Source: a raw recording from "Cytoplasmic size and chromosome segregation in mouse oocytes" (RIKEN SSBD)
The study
The authors artificially halve or double the cytoplasm of mouse oocytes, film them and controls through meiosis I, and test whether cytoplasmic size affects the acentrosomal spindle and chromosome segregation.

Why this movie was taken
It is one of many raw recordings collected to compare oocytes of different cytoplasmic size. Whether this oocyte is halved, doubled or a control was not recorded. It was not chosen for what it shows and may be uneventful. Left, confocal fluorescence, a maximum projection of 11 planes 4 µm apart: green (EGFP channel) is probably spindle microtubules and magenta (mCherry channel) probably chromosomes, both inferred because the archive names no markers. Right, transmitted light, middle plane only. The field is 53 µm (0.119 µm per pixel), so the whole cell may not be visible. 200 frames, about 5.04 min apart, 0 to 1003 min; the stage at the first frame is not recorded. 17 frames are missing and black. Whole-field jumps are probably microscope re-centring. Images are smoothed, with fixed contrast per channel; bleaching is uncorrected.

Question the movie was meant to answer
How do the spindle and chromosomes behave over time in this oocyte, and does that depend on cytoplasmic size?

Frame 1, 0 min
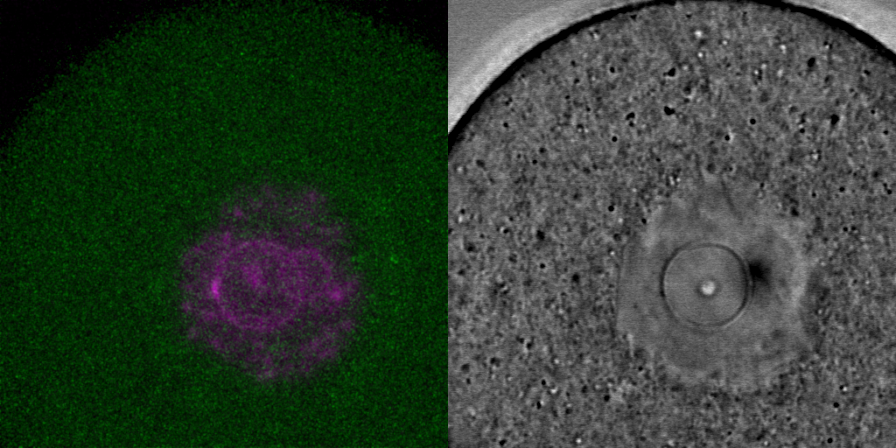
This mouse oocyte is still in prophase I, or just leaving it, with its chromosomes held in a large nucleus, the germinal vesicle. In the frame, a clear zone about 20 µm across excludes the granular cytoplasm and contains a sharp-edged, intact nucleolus about 10 µm wide. The chromosome marker, probably a histone, fills this zone and concentrates in a rim around the nucleolus with a few brighter clumps, as in the surrounded-nucleolus chromatin typical of full-grown, competent oocytes. The zone's ragged outline may mean that the envelope is folding or starting to break down, but one frame cannot show that. The probable microtubule marker is diffuse in the cytoplasm and weaker over the nucleus, and no spindle has formed.

In mouse oocytes generally, Cdk1 activation dissolves the envelope. Microtubules then grow around the chromosomes from many acentriolar organizing centres and sort into a bipolar spindle over hours. Paired homologs align, separate at anaphase I, and one set leaves in a small polar body.

The experiment asks whether cytoplasmic volume, which supplies spindle components and dilutes nuclear factors and checkpoint signals, alters this sequence. This oocyte extends beyond the field, so its size class remains unknown.

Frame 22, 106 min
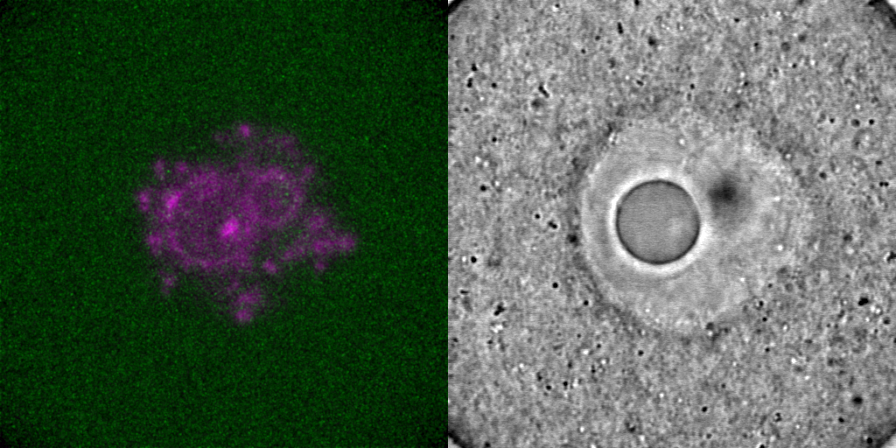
The oocyte is condensing its chromosomes inside a nucleus that still looks intact, so it is probably in late prophase I, approaching germinal vesicle breakdown. The chromosome marker starts as a fairly even nuclear haze. It gathers gradually into discrete clumps near the nuclear edge and around the nucleolus, and most distinctly between about 70 and 106 min. Rising Cdk1 activity and condensin loading probably drive this, although neither is visible here.

The nucleus still excludes cytoplasmic granules, and the nucleolus stays round and sharp at about 10 µm. In mouse oocytes generally, the nucleolus disperses around the time of breakdown, so its survival argues against completed breakdown. The ragged outline at 0 min had become rounder by 20–50 min, so it may have been envelope folding. Chromatin also rings the dark body beside the nucleolus, probably a second nucleolus-like body.

No spindle has formed, but one compact focus of the probable microtubule marker appears over the nucleus at 60 min, grows to about 5 by 3 µm at 71–76 min, draws out into a strip at 91 min and is lost by about 101 min. It is probably an acentriolar organizing centre on the envelope. In mouse oocytes, PLK1 loosens such centres and dynein stretches and fragments them before breakdown (PMC4501430), although movement out of the imaged depth could also explain the fading.

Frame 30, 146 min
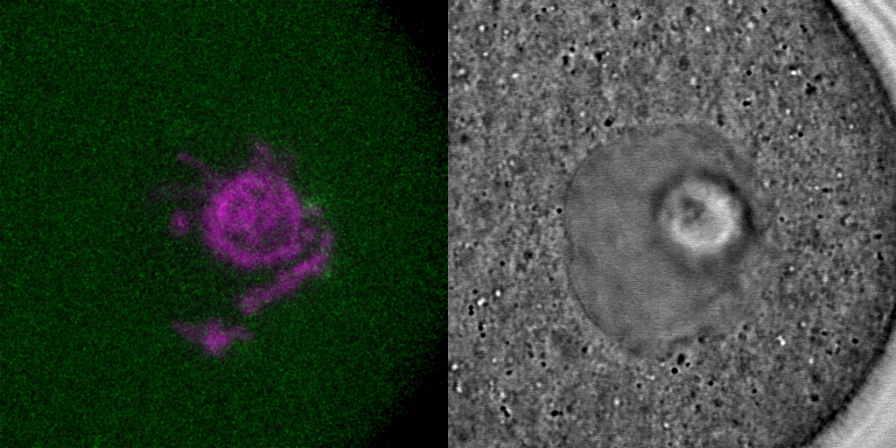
The oocyte has condensed its chromosomes into distinct threads and is probably starting germinal vesicle breakdown. The chromosome marker is still clumpy through 126 min. From about 131 min the clumps draw toward the nucleolus and one side of the nucleus, and by 146 min they form a tight shell on the nucleolus, a curved string of rods and a separate cluster. The nuclear haze has also faded, through chromatin condensation, leakage of free marker across a permeable envelope, or both.

The envelope is probably failing locally: on the side facing the nearby cell cortex, the nuclear border blurs from about 131–141 min, while the opposite border stays sharp and granules remain mostly excluded. Two foci of the probable microtubule marker, about 2–3 µm across, appear beside the chromosomes on that side at 146 min, the first clear ones since the nuclear focus faded at about 100 min. They may be separated organizing centres now gaining microtubules.

The nucleolus stays sharp through 141 min, then looks smaller and blurred; it may be dissolving or simply out of focus. The second body's shadow has come to overlap it, so fusion cannot be judged.

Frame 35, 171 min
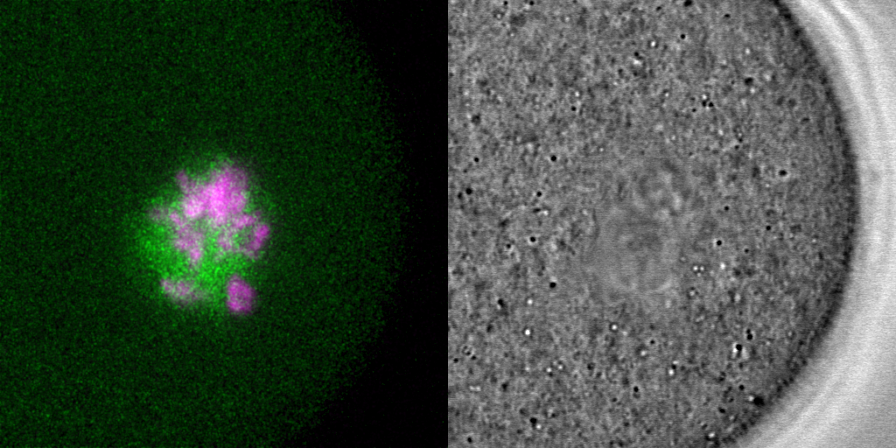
The oocyte has completed germinal vesicle breakdown and begun building its spindle. Between 146 and 151 min the sharp nuclear border disappears and the nucleolus is lost; chromatin that had ringed it collapses into a smaller, solid clump, so the nucleolus was probably dissolving at 146 min rather than just out of focus. Cytoplasmic granules then close in on the clear zone, which shrinks steadily.

Microtubule assembly follows with a short lag. The probable microtubule marker forms faint patches around the chromosomes at 156 min, strengthens by 161 min, and from 166 min fills the former nuclear space between them. Chromatin-generated Ran-GTP and acentriolar organizing centres probably drive this, as known in mouse oocytes, but discrete centres are not resolved here.

The chromosomes shorten from threads into thick clumps, and their group contracts from about 25 to 18 µm, through compaction, microtubule capture or loss of nuclear support. The microtubule mass is still a ball without poles, and the chromosomes are not aligned.

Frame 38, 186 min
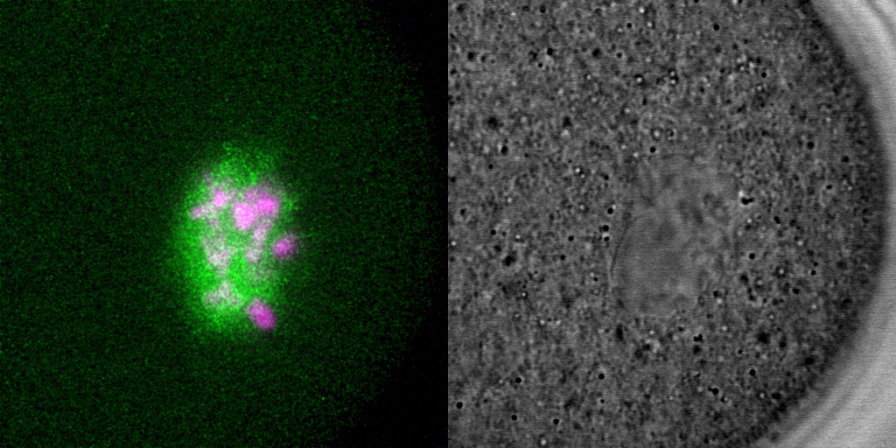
The oocyte is enlarging its microtubule mass and starting to stretch it, about 35 min after germinal vesicle breakdown. The probable microtubule marker brightens and now surrounds most chromosomes. The mass changes from a ragged ball to an oval of roughly 22 by 14 µm, its long axis nearly parallel to the nearby cortex. Both ends are broad, so this is not yet a bipolar spindle. Sorting by motors such as kinesin-5 probably begins around now, but the oval may simply follow the spread of the chromosomes.

The large chromosome cluster loosens into separate compact bodies, probably bivalents individualizing as condensation continues and microtubules push on their arms. Two bodies on the cortex-facing side stay at the edge, where the microtubule signal is weak, so they may be poorly captured. In mouse oocytes, chromosomes often move to the surface of the ball before forming a belt; no belt or alignment is visible here.

The microtubule-filled region still excludes granules.

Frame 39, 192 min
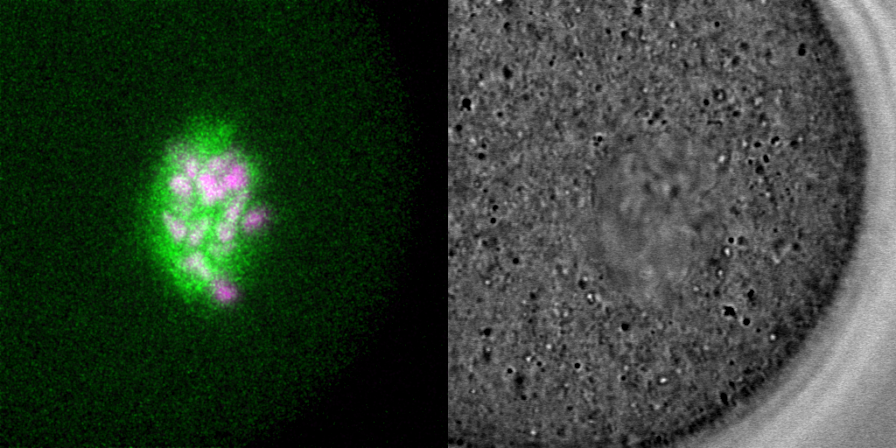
The oocyte keeps building microtubules among its chromosomes, but it has not yet organised them into a bipolar spindle. The probable microtubule marker becomes more continuous between the chromosomes and forms a clearer chromosome-free cap at the end of the oval farthest from the lower outlying bivalent. The oval stays about 22 by 13 µm and that cap is broad, so it may be excess polymer rather than an early pole.

Several chromosome bodies now stand out as separate short rods, supporting individualisation of bivalents by continued condensation and microtubule pushing. Only about a dozen bodies can be told apart, fewer than the 20 bivalents expected in mouse, so some still overlap in projection. They remain scattered, with no belt or alignment.

The two cortex-facing bivalents have neither been drawn in nor escaped: they stay about 9 µm apart at the microtubule edge. The assembly's displacement is largely shared by the cell edge, so it is not evidence of spindle migration.

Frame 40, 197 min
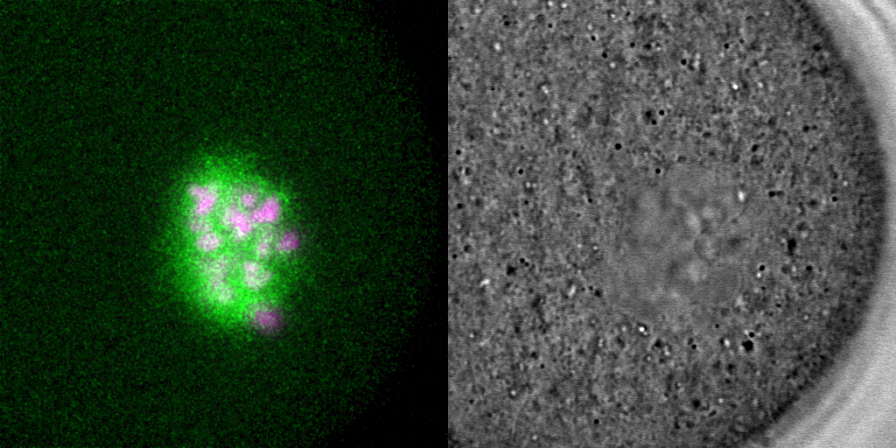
The oocyte is still rearranging its bivalents within a dense, apolar microtubule mass, about 45 min after germinal vesicle breakdown. The mass remains about 21 by 14 µm with both ends broad. The probable microtubule marker now fills the end near the lower outlying bivalent more strongly, while the cap at the opposite end is less distinct. That weakens the idea that the cap was an early pole and fits polymer still being redistributed.

Several bivalents change position or orientation within 5 min: the elongated pair near the cortex-facing side no longer forms a continuous line, and a cluster stands out at the opposite upper edge. Microtubule growth and motors on chromosome arms probably push them about, although tumbling through depth could look similar in projection. There is still no belt.

The two outlying bivalents stay about 9–10 µm apart at the edge, so their capture has not visibly advanced. Most of the assembly's displacement again follows the cell edge; any residual of 1–2 µm is too small to call migration.

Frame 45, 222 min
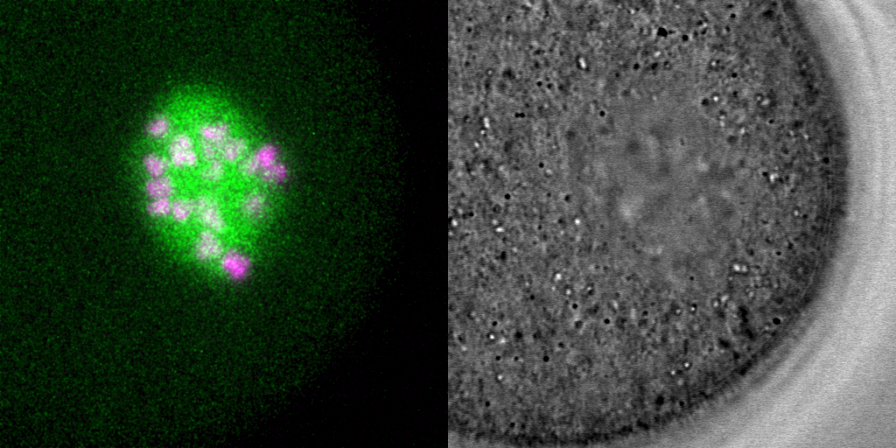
About 70 min after germinal vesicle breakdown, the oocyte is moving bivalents outward while polymer fills the centre of the microtubule mass. At 207 min several bodies still lie well inside. By 222 min four or five bodies line one flank and others the cortex-facing flank, with stronger probable microtubule signal between them, although some still project over the interior. In mouse oocytes generally, this outward step precedes the prometaphase belt. Arm-pushing kinesins and microtubule growth probably drive it, but depth is collapsed here and no belt has formed.

A chromosome-free microtubule cap persists from 207 min at the end opposite the lower outlying bivalent, so the cap's loss at 197 min was temporary. It remains broad, and the opposite taper seen at 212–217 min is weaker at 222 min, so neither is a convincing pole.

The two outlying bivalents drift from about 9 to 12 µm apart, consistent with outward pushing, but stay attached to the edge of the mass. More bodies are now separable, supporting continued individualisation.

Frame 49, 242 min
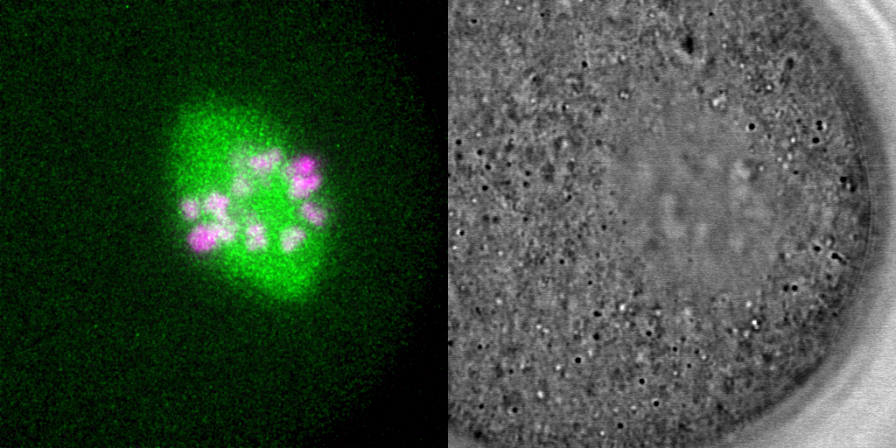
The oocyte has gathered its bivalents into a prometaphase belt around an elongating, bipolar microtubule array, about 90 min after germinal vesicle breakdown. At 227 min bivalents still occupy the lower end of the mass. By 232–237 min the probable microtubule marker extends past them, and by 242 min they form an open ring, about 16 by 11 µm, around a microtubule-rich core. Because the ring is open, the spindle axis is probably tilted in depth.

Both ends are now free of chromosomes, and the array has lengthened from about 24 to 28 µm. Kinesin-5 sliding of antiparallel microtubules probably drives this, while arm-pushing motors collect bivalents at the equator. The ends remain broad, so the poles are unfocused. The belt is not yet a metaphase plate.

The lower outlying bivalent appears to have moved toward the belt, so it was not lost from the spindle. The persistent upper cap now looks like a forming spindle half rather than merely excess polymer.

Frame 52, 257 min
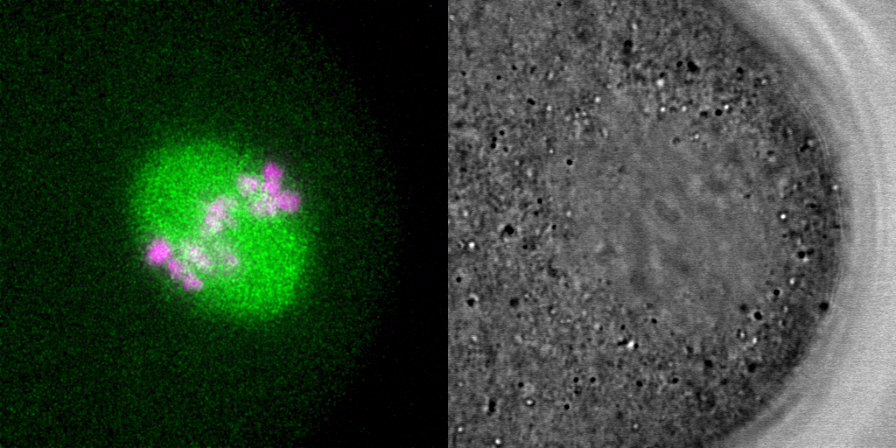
About 105 min after germinal vesicle breakdown, the oocyte is turning its open chromosome ring into a narrower equatorial belt across a bipolar, barrel-shaped spindle. The ring is still open at 247 min, its two sides close together at 252 min, and by 257 min the bivalents form an uneven band about 19 µm long and 6–7 µm deep between two chromosome-free spindle halves.

Rotation of a tilted ring towards edge-on could produce this, but it should also lengthen the projected spindle. Instead the probable microtubule marker shortens by about 1–2 µm and its ends become blunter, so bivalents probably also move along the axis, driven by arm-pushing motors and early kinetochore attachments. The shortening also means elongation has not continued.

The band is staggered, with gaps and bodies off its midline, so this is prometaphase congression, not a metaphase plate. The spindle's centre comes from about 22 to 20 µm from the nearby cell edge, and its flank from about 11 to 9 µm. This may be the start of a move toward the cortex, although the turning of the spindle axis and its widening could account for much of it.

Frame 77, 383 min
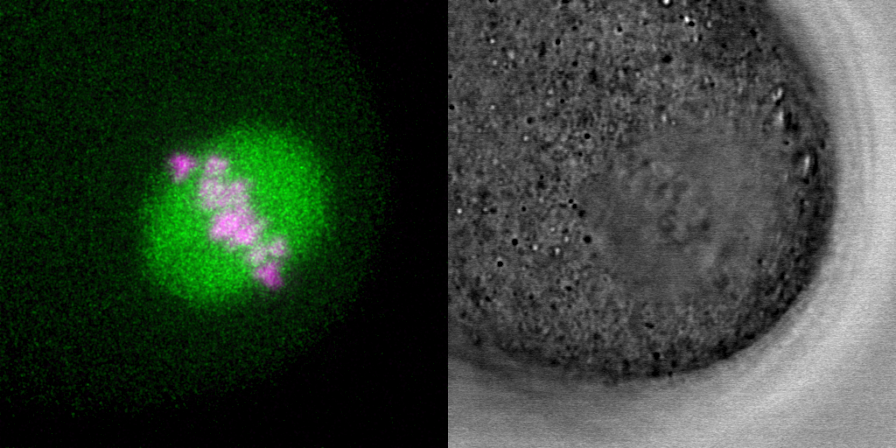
About 235 min after germinal vesicle breakdown, the oocyte has gathered its bivalents into its tightest equatorial band so far, close to a metaphase plate. Congression was not steady, and the 257 min belt was not lasting progress. It reopens by 297 min, with several bivalents still lying in one spindle half at 323–343 min. By 363 min one clear straggler remains, and by 383 min a staggered band about 17–18 µm long and 4–6 µm deep crosses the spindle. Tilt may explain part of the reopening, but unstable kinetochore attachments, corrected by Aurora B/C as known in mouse oocytes, probably contribute.

The spindle stays a broad-ended barrel of about 24 µm and its axis turns by roughly 85° in projection, through spindle rotation or rolling of the whole oocyte. It has also come closer to the cell edge: its centre now lies about 17 µm away, against 20 µm at 257 min, and its margin only 6–7 µm away, mostly gained by about 297 min. Actin-driven migration could do this, but so could rolling or a change of cell shape.

The cell section in this plane looks only about 50 µm wide, against about 65 µm before 257 min. The plane that follows the chromosomes may now cut the oocyte nearer its top or bottom, so the spindle could also have moved in depth, and this arc cannot give the size class.

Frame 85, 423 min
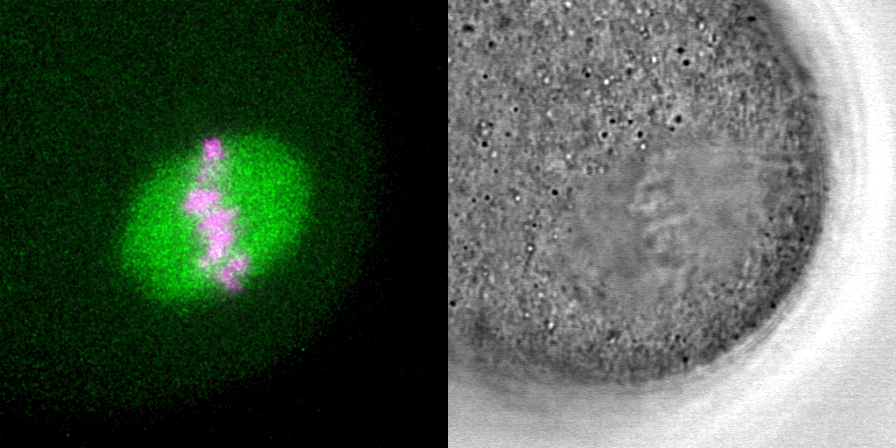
About 275 min after germinal vesicle breakdown, the oocyte is still fine-tuning bivalent alignment, now in a narrower, more continuous metaphase-like plate. Progress again reverses briefly: the band broadens at 388–398 min as several bivalents spread along the spindle axis, tightens by 403 min and stays compact at 418–423 min, about 17–18 µm long and mostly 4–5 µm deep. Kinetochores probably exchange faulty attachments for bioriented ones, although tilt could also alter the band's apparent depth.

An outlying bivalent that sits beside the band's upper end through 403 min lies in line with it by 418 min. The bivalents at both ends remain at the spindle rim, where the probable microtubule signal is weaker, so their attachments may mature late.

The plate turns by roughly 30° in projection, more than the spindle, leaving it oblique to the spindle axis. The spindle remains about 25 µm long and broad-ended, and its distance to the nearby cortex barely changes. Neither migration nor homolog separation is visible.

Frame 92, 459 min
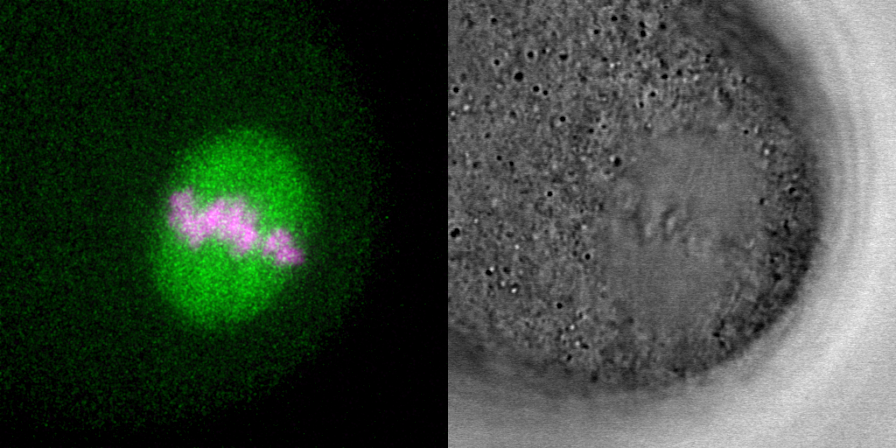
About 310 min after germinal vesicle breakdown, the oocyte is still in a metaphase-I-like state, correcting individual bivalents while its spindle and plate turn together. The band broadens at 444 min, when one bivalent sits about 4 µm off its midline in a spindle half. It is close to the band by 449 min and no longer separate by 459 min. Microtubule pulling on its kinetochores probably recongressed it after a faulty attachment, although tilt could exaggerate the offset.

The spindle rotates by roughly 35–40° in projection and the plate by about 60° in the same direction, so the plate has caught up and ends nearly perpendicular to the spindle axis. Their shared turn suggests rotation of the whole assembly, by cytoplasmic forces or rolling of the oocyte, while the plate's extra turn fits bivalents settling at the equator. The spindle keeps its broad ends and roughly 24 µm length, with little change in its distance from the cortex.

The gap before the cortex-facing bivalents runs along the plate, not toward the poles, so it is not homolog separation. Anaphase has not begun.

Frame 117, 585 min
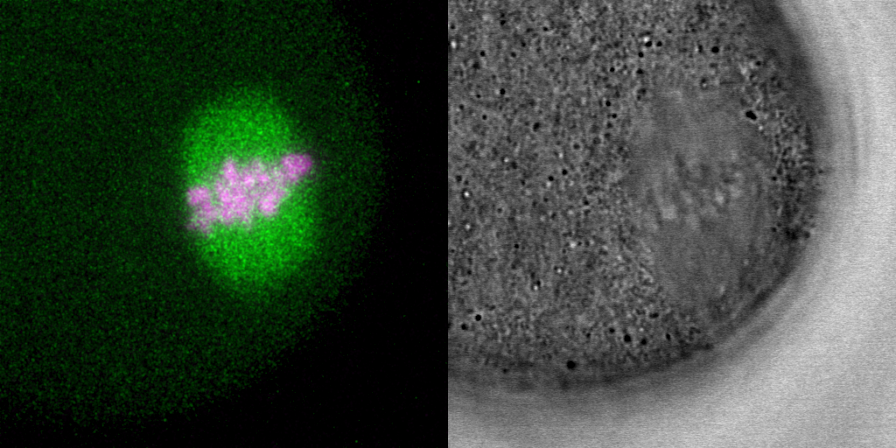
About 435 min after germinal vesicle breakdown, the oocyte still holds its homologs together in a metaphase-I-like state; anaphase has not begun. In mouse oocytes generally, anaphase often starts about 7–10 hours after breakdown, so this is not clearly a delay.

Alignment remains dynamic. Bivalents project toward both poles at 524 min, and at 565 min one thin extension reaches about 6 µm from the midline and is gone at 570 min, so it was probably a bivalent briefly stretched by kinetochore pulling. The whole band then opens into two uneven rows at 575–580 min, about 10 µm deep overall, and is a single band 6–7 µm deep again by 585 min. Reversal within 10 min, without spindle lengthening, argues against homolog separation; brief tilt of a ring-like plate or a shared stretch of many bivalents would fit. The cortex-facing bivalent stays at the spindle rim, often set slightly apart.

The spindle and plate rock together, and the spindle remains a broad barrel of about 23–24 µm. The layer between its lower half and the cortex has thinned by roughly 2 µm and its centre now lies about 14 µm from the cell edge, its closest so far. This fits a slow actin-driven approach, although rotation could also bring that end closer.

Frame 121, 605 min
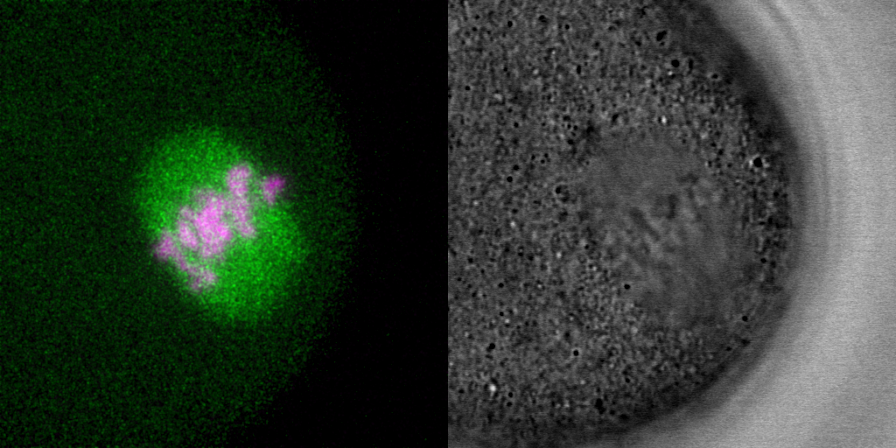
About 455 min after germinal vesicle breakdown, the oocyte still has its bivalents under opposing pulls in a metaphase-I-like state, without anaphase. Several bivalents appear as parallel rods running roughly toward the poles, most clearly in transmitted light at 590–595 min and still visible at 605 min. This is the orientation expected when homologous kinetochores pull against chiasmata held by arm cohesin.

The plate loosens: bodies spread along the spindle axis, gaps open between them, and the central group is about 7 µm deep. This could reflect bivalent stretching before anaphase, renewed attachment correction or tilt. No two sets are moving apart, so homolog separation cannot be claimed. The cortex-facing bivalent lies 2–3 µm beyond its neighbours at 605 min, but sideways along the plate, at the weakly microtubule-filled rim.

The spindle stays about 24–25 µm long and turns with the plate by roughly 15–20°. Granules still separate it from the cortex, so the apparent thinning at 585 min has not become a clear approach.

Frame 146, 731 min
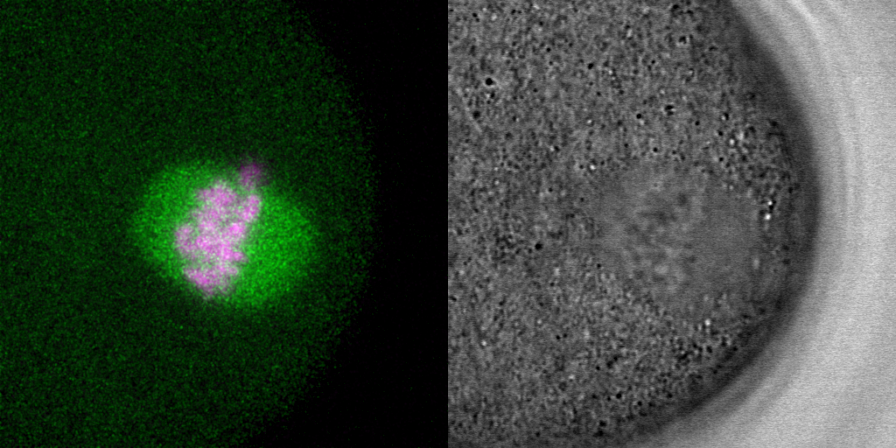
About 580 min after germinal vesicle breakdown, the oocyte still holds its homologs together, near the late end of the usual window for anaphase I. The checkpoint is probably restraining APC/C until attachments stabilise. Smaller oocytes are known to have a stricter checkpoint, but timing alone cannot assign this one's size.

Alignment stays unsteady. The plate is loose at 625 min and tightens by 665 min, with one bivalent pulled toward a pole. By 711–731 min it spans 7–8 µm along the axis. Tilt probably explains much of this last broadening: the spindle also shortens from about 25 to 22 µm in projection, and the parallel rods become rounder bodies in transmitted light by 731 min.

The spindle and plate turn together by roughly 40°, so one pole now points more directly at the nearby cortex. This could suit pole-first migration, but 5–6 µm of cytoplasm remains. The rim bivalent persists beside the plate's end, where microtubule signal is weak; it may still lack stable biorientation.

